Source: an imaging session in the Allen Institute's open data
# When this mouse stopped running, the middle of its visual cortex responded to different pictures

Running is usually said to turn up the volume of mouse visual cortex while leaving each neuron's preferences alone. In this mouse, most selective cells near the cortical surface and at the greatest depth recorded did keep their favourite picture. Most cells in between did not. When the animal paused for a couple of seconds, neurons 247 µm down responded to different pictures, and within a second of its setting off again they had switched back. The eye was not tracked, so the cells may have been seeing a shifted view with their tuning unchanged.

Other properties also changed over short distances. Less than 40 µm above that depth lay the fastest cells in the column, many of which fired when a picture vanished. At and just below it lay cells that were active in the blank between pictures. The mouse supplied one more experiment by giving up its task after 13 minutes and running on for the rest of the hour.

## The tissue and the experiment

Primary visual cortex (V1) receives the eye's signals through the thalamus, mainly in layer 4 and the lower part of layer 3. These cells drive the upper layers, which in turn drive layer 5 and other cortical areas. Each stage pools its inputs, so each can describe the same scene differently.

The Allen Institute imaged one column of V1, 400 µm wide, in a five-month-old female mouse, head-fixed on a running disc. Eight planes from 53 to 326 µm deep held 3,959 cell bodies. The calcium indicator, jGCaMP8s, was expressed in neurons of all types and concentrated in their cell bodies. Most of the cells should therefore be excitatory, with inhibitory cells mixed in unmarked. Responses below are percentage increases in fluorescence, an indirect measure of firing. Each plane was imaged 9.5 times a second, so finer timings are averages over many flashes.

No marker identified the layers. Cell bodies were sparse at 53 µm, crowded and about 10.5 µm across from 92 to 247 µm, and larger and sparser at 326 µm, about 12.5 µm. My working guess is that 210–287 µm spans the thalamic input zone and that 326 µm reaches the top of layer 5. These depths are shallower than the textbook ones, so I name the cells by depth.

The mouse was in training on a change detection task. One of eight natural pictures flashed for 250 ms, with 500 ms of grey between flashes, and repeated until another replaced it. Licking after a change earned water. Five minutes of grey screen came before and after the hour of pictures, and a short film ended the session. The mouse ran for 87% of the time, typically at 42 cm/s. No pupil or gaze measurements were available. Uncited numbers all come from this one session, and most describe the long stretch after the mouse quit, when it rarely licked and earned no water.

## A fast sheet marks the arrival and departure of a picture

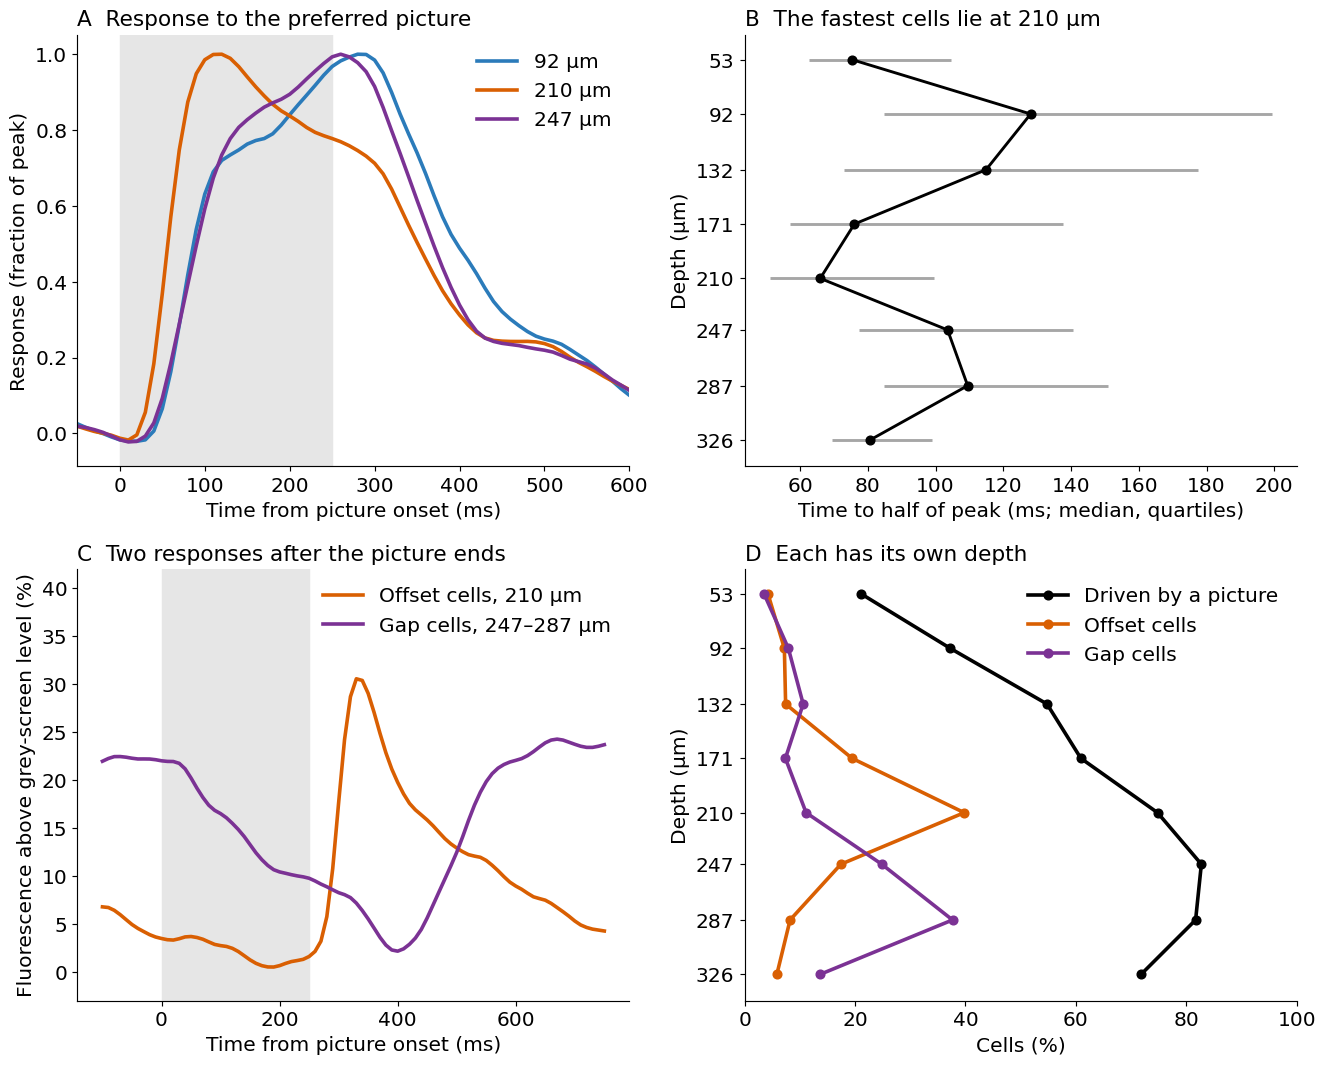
At least one picture reliably raised fluorescence by 5% or more in 64% of cells, against 0.1% when flash times were scrambled. A typical responsive cell answered to two of the eight. The responsive share climbed from 37% at 92 µm to 83% at 247 µm (panel D), much as it does for gratings (O'Herron et al., 2020, eNeuro).

Timing followed no such smooth gradient (panels A and B). Strongly driven cells at 210 µm reached half their peak a median of 66 ms after the picture appeared. Cells one plane deeper took 104 ms, and those at 92 µm, a broad mixture of quick and late risers, took 128 ms. At 210 µm, 59% of them were already fading while the picture was still on, compared with 18% at 247 µm, where most responses kept building. Cells at 326 µm were quick again, at 81 ms.

The fast sheet also signalled disappearance. At 210 µm, 40% of cells gave a sharp burst when a particular picture went off, reaching half height in about 47 ms (panel C). Such offset cells made up a fifth or less of the two neighbouring planes and 4–8% of the others. They were concentrated at 210 µm in every quarter of the field, and their bursts were more than ten times the signal in the surrounding tissue. Seventy per cent of offset cells also responded to some picture's onset. Only 9% responded to the onset of the picture whose removal excited them most, where chance would give about a quarter.

This is how a cell should behave if it reports a change of local contrast in one direction. Removing a dark patch and presenting a bright one are then much the same event. A plausible source is a transient class of thalamic input that ends in a narrow stratum, though nothing here traces those axons. The distinction may need abrupt stimuli to show itself: during the film, responses at 210 µm were no briefer than those at 247 µm.

## Deeper cells fill the blank between pictures

A second, slower response followed the offset burst. In 15% of all cells, activity dipped about 150 ms after a picture ended and then climbed to a plateau, well above the cell's level on a prolonged grey screen (panel C). A lingering calcium signal could only have decayed, so the climb implies fresh activity. These gap cells made up 25% of the population at 247 µm and 38% at 287 µm, against 4–14% elsewhere. Only 67 of the 609 were also offset cells.

A gap cell typically did this after just one of the eight pictures. In only 4% did that picture excite the cell while it was on the screen, or 8% at its first showing, before any plateau had formed. The plateau grew with repetition. It stood 8% above the grey-screen level after the first showing, 17% after the second and 26% after the fifth, where it levelled off.

In the running mouse, the cortex thus holds a picture-specific trace while the screen is blank, carried by cells that the picture itself seldom drives. My guess is that it is the neural form of a negative afterimage. Repeated flashes would adapt the retina or thalamus to one pattern of light and dark, so that uniform grey acts as the opposite pattern. Rebound from accumulating inhibition, or anticipation of the next flash, could look similar. The trace does not require the mouse to be using it, since these measurements come from after it had quit. It did fade when the mouse paused, to about 40% of its running size.

## A pause changes which pictures the middle cells prefer

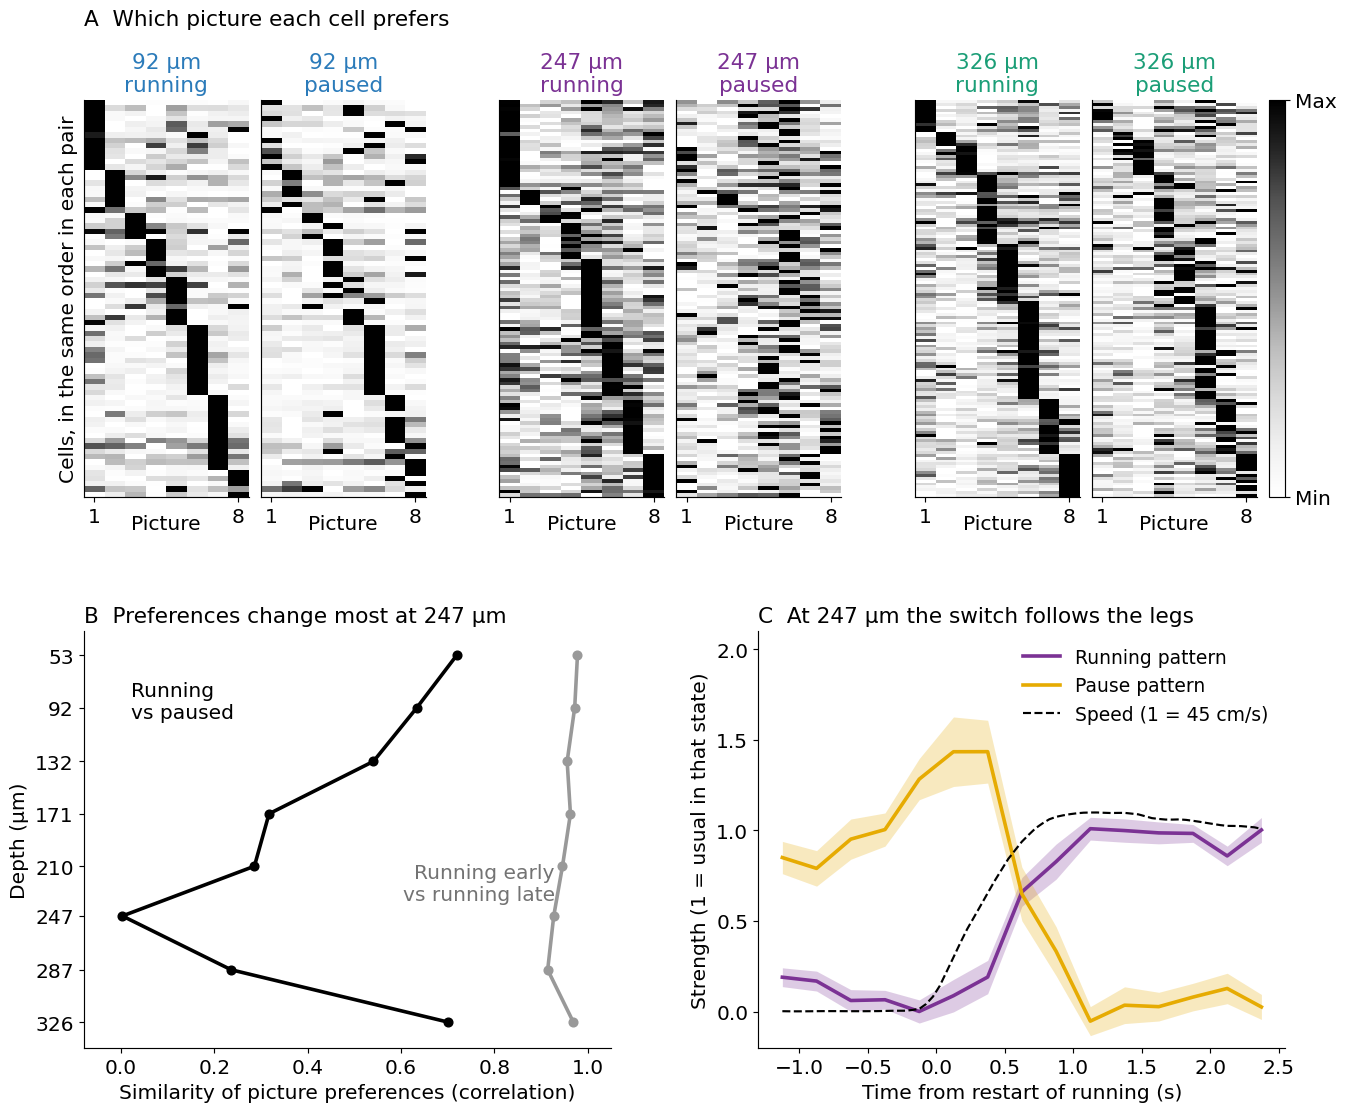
After quitting, the mouse broke its run with 122 pauses, of median length 2.2 s. Among cells at 247 µm that were clearly selective both during running and during pauses, only 12 of 110 kept the same favourite picture (panel A). That is 11%, no better than a one-in-eight guess. When comparable stretches of running stood in for the pauses, 79% kept it. Cells well above and below were far steadier through real pauses: 68% kept their favourite at 92 µm, and 62% at 326 µm.

The whole population showed the same profile, a broad trough from 171 to 287 µm (panel B). Allowing for measurement noise, the correlation between running and paused preferences was 0.63 at 92 µm, 0.29 at 210 µm, 0.00 at 247 µm, 0.24 at 287 µm and 0.70 at 326 µm. Preferences during running, compared early and late in the stretch after quitting, correlated above 0.9 at every depth.

The middle cells still distinguished the pictures during pauses, using a different code. A readout of the 247 µm cells trained during running named the picture on 98% of new running flashes but only 28% of paused ones. Trained on pauses, it named 82% of new paused flashes. At 326 µm, the readout trained during running still scored 95% in pauses.

Movement of the brain could bring different cells into focus, but it fits poorly. The pattern of resting brightness across cells at 247 µm was almost unchanged between states (correlation 0.98). Cells also kept their character. At 210 µm, 54% of offset cells still gave offset bursts in pauses, usually to a different picture, compared with 12% of their neighbours. The loss of preferences at 247 µm appeared in both the earlier and the later pauses, and with or without correction for background fluorescence.

The likeliest explanation, I think, is that the eye rests in a different position when the mouse stops. A cell with a small receptive field would then see a different scrap of each picture, while a cell that pools across positions would hardly notice. Layer 5 cells in mouse V1 are known to have larger, less linear receptive fields than layer 4 cells (Niell and Stryker, 2008, Journal of Neuroscience). On this reading the depth profile would show the cortex building tolerance to image position over roughly 100 µm of tissue.

Two observations suggest that speed alone does not set the preferences. As the mouse set off, the pause pattern first grew about 40% stronger, and it gave way to the running pattern only about 0.6 s later (panel C). Amplification and switching therefore had different timing. The smaller changes at other depths reversed at about the same moment, as if one event reached the whole column. Cells at 247 µm were also the least stable between the working and idle periods, at equal running speed: their preferences correlated at 0.73, against more than 0.9 at 92 and 326 µm.

Other observations give the gaze account no help. The patchy map of responses did not visibly slide across the cortex. Offset responses did not turn into onset responses, as a small displacement might cause. During the film, which contained only 33 s of pauses, the depths differed much less. A change of pupil size or eyelid position, or a real switch between thalamic inputs, remains possible.

## Running sustains the slow band

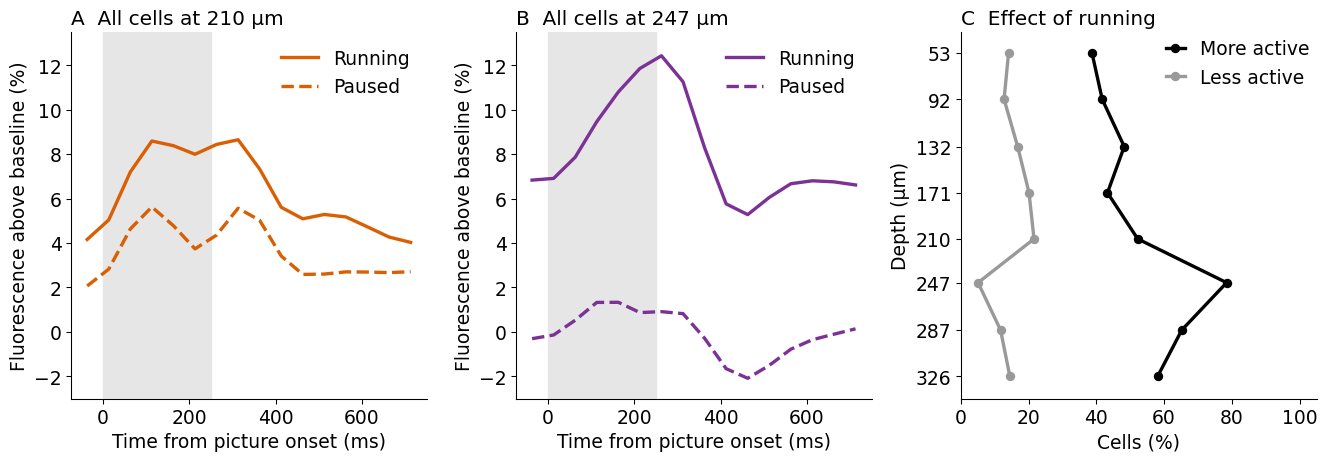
Running also changed how active cells were. Averaged across pictures, 55% of cells were reliably more active during running and 15% less active, where chance would give about 1% in total. The fast sheet was the most divided, with 52% raised and 22% lowered. One plane deeper the cells were nearly unanimous, with 78% raised and 5% lowered (panel C). Their mean fluorescence rose by 8.3%, three to five times the rise in any plane above them. Mean firing, inferred from the fluorescence, rose 1.7-fold at 247 µm and hardly changed at 132–210 µm.

In pauses, the fast sheet kept its two peaks, one for onset and one for offset (panel A). The band at 247 µm lost both its steady background and most of its slowly building response, which shrank to 30% of the running size (panel B). Taking each cell's best picture in each state, the early part of the response kept 71% of its size and the late part only 44%. Locomotion is known to move V1 neurons from transient to sustained firing (Horrocks et al., 2024, Nature Communications). Here the gain in sustained activity was greatest at 247–287 µm.

A change of view cannot easily explain all of this. Cells that running excited during the pictures tended to be excited by it on the blank screen too (rank correlation 0.54), although that estimate rests on only 22 s of stillness. The rise at 247 µm was then only about 3%, so more than half of it seems to need the pictures. Extra thalamic drive or neuromodulation probably contributes, since locomotion already alters responses in the thalamus (Aydın et al., 2018, Nature Communications). These brief pauses probably say little about a resting or drowsy animal.

## Repetition costs the upper and deepest cells most

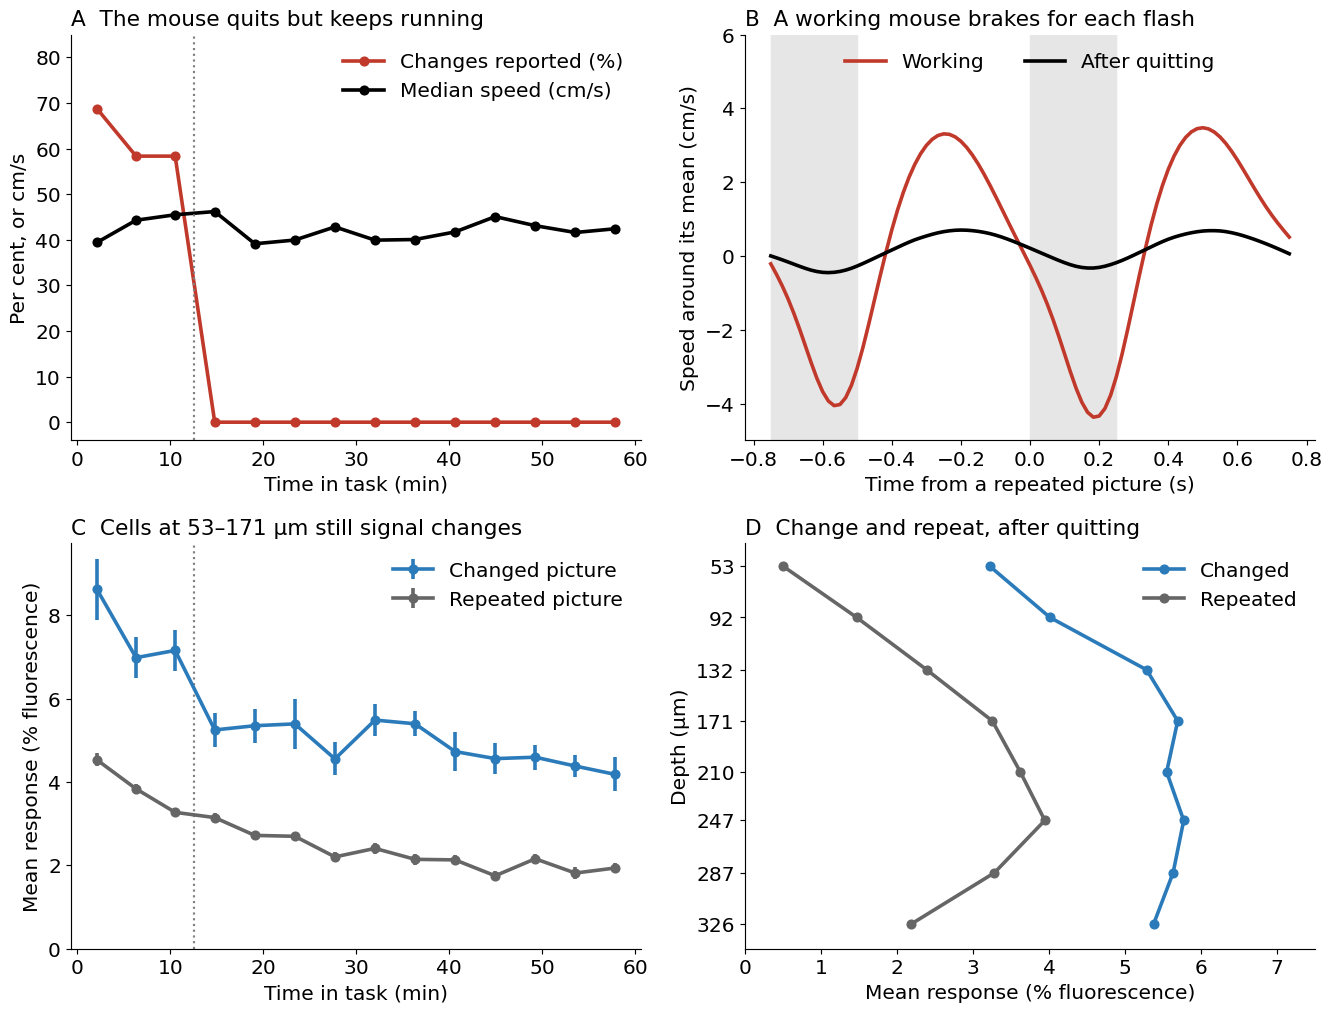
A changed picture evoked 1.9 times the population response of a well-repeated one, even though the mouse was ignoring it. Seventeen per cent of cells responded reliably more to changes and 1% reliably less. The advantage was 2.7-fold at 92 µm, 1.5-fold at 210–247 µm and 2.5-fold at 326 µm.

This profile came mostly from the repeats (panel D). From 132 µm downward, a changed picture evoked nearly the same mean response everywhere, between 5.3% and 5.8%. A repeated one evoked 3.9% at 247 µm but only 2.4% at 132 µm and 2.2% at 326 µm.

The depths that best kept their preferences through a pause were thus also those that best singled out a new picture. Both properties would be expected of cells a synapse or two beyond the input. Short-term synaptic depression can supply the memory this task needs (Hu et al., 2021, PLoS Computational Biology), and each further depressing synapse would remove more of a repeated signal. That mechanism was not tested here.

## The change signal outlasts the mouse's interest

For 12.6 minutes the mouse worked competently. It reported 39 of 64 changes and licked at only 2% of comparable repeats. Then, after about 0.3 ml of water, it stopped, and reported none of the remaining 274 (panel A). Its median speed barely changed, from 43 to 42 cm/s, but the rhythm of its running did. While working it began slowing before each flash and sped up afterwards, a swing of 7.7 cm/s that fell to 1.0 cm/s after it quit (panel B). It seems to have been preparing to stop and lick at every picture.

V1 went on detecting changes. On single flashes during running, the population distinguished a change from the preceding repeat with 96% accuracy both before and after the mouse quit. The failure to respond therefore probably arose in motivation or decision circuits beyond V1.

The signal did weaken. Between the six minutes before quitting and the six after, the upper cells' response to changes during running fell by 28%, while their response to repeats fell by about a tenth or less (panel C). The drop for changes exceeded the session's gradual decline. The deep cells' change response fell by 22%, too similar a figure to single out the upper layers. Attention or arousal might add this extra response in a working animal. But the mouse quit only once, and it also braked hard after changes while working, so attention and movement cannot be told apart.

## On a blank screen, activity bears little trace of the pictures

The slow band was also the busiest without a stimulus. As the mouse ran facing the grey screen, the median cell at 247–287 µm showed about three times the inferred firing of one at 210 µm, and four to six times that of one at 92 µm. Cells fluctuated largely independently, with mean pairwise correlations of 0.01–0.03.

The weak coupling had a lasting structure. With running speed and the column-wide fluctuation set aside, pairs that varied together before the task tended to do so an hour later (correlation across pairs 0.22). The same pairs shared their flash-to-flash variability during the pictures (0.24). Liking the same pictures predicted their coupling far less well (0.03–0.05), though eight pictures sample a cell's tuning only coarsely. Both links were stronger at 287 µm, about 0.5 for shared variability and 0.1 for shared preferences.

The population patterns that distinguished the eight pictures held less than 1% of spontaneous variance, both before the task and after it. Their share was about three times the chance level of 0.2%, but fell well short of the 3% held by an equal number of the column's own recurring patterns. Spontaneous activity therefore resembled the variability around visual responses more than the responses themselves. Shared inputs that carry the animal's state, and cut across picture preferences, would produce this.

## What to take from one column

In this mouse, neurons less than 40 µm apart in depth differed in speed, in their response to a picture's removal and in their dependence on running. An average over "the middle layers" would have blended a fast, transient sheet with a slow, sustained one. Well above and below both, cells kept more of their preferences when the animal stopped and responded less to what they had just seen. Whether a shift of gaze causes the switch in the middle is the main open question, and a recording of the eye during such pauses would test it directly.

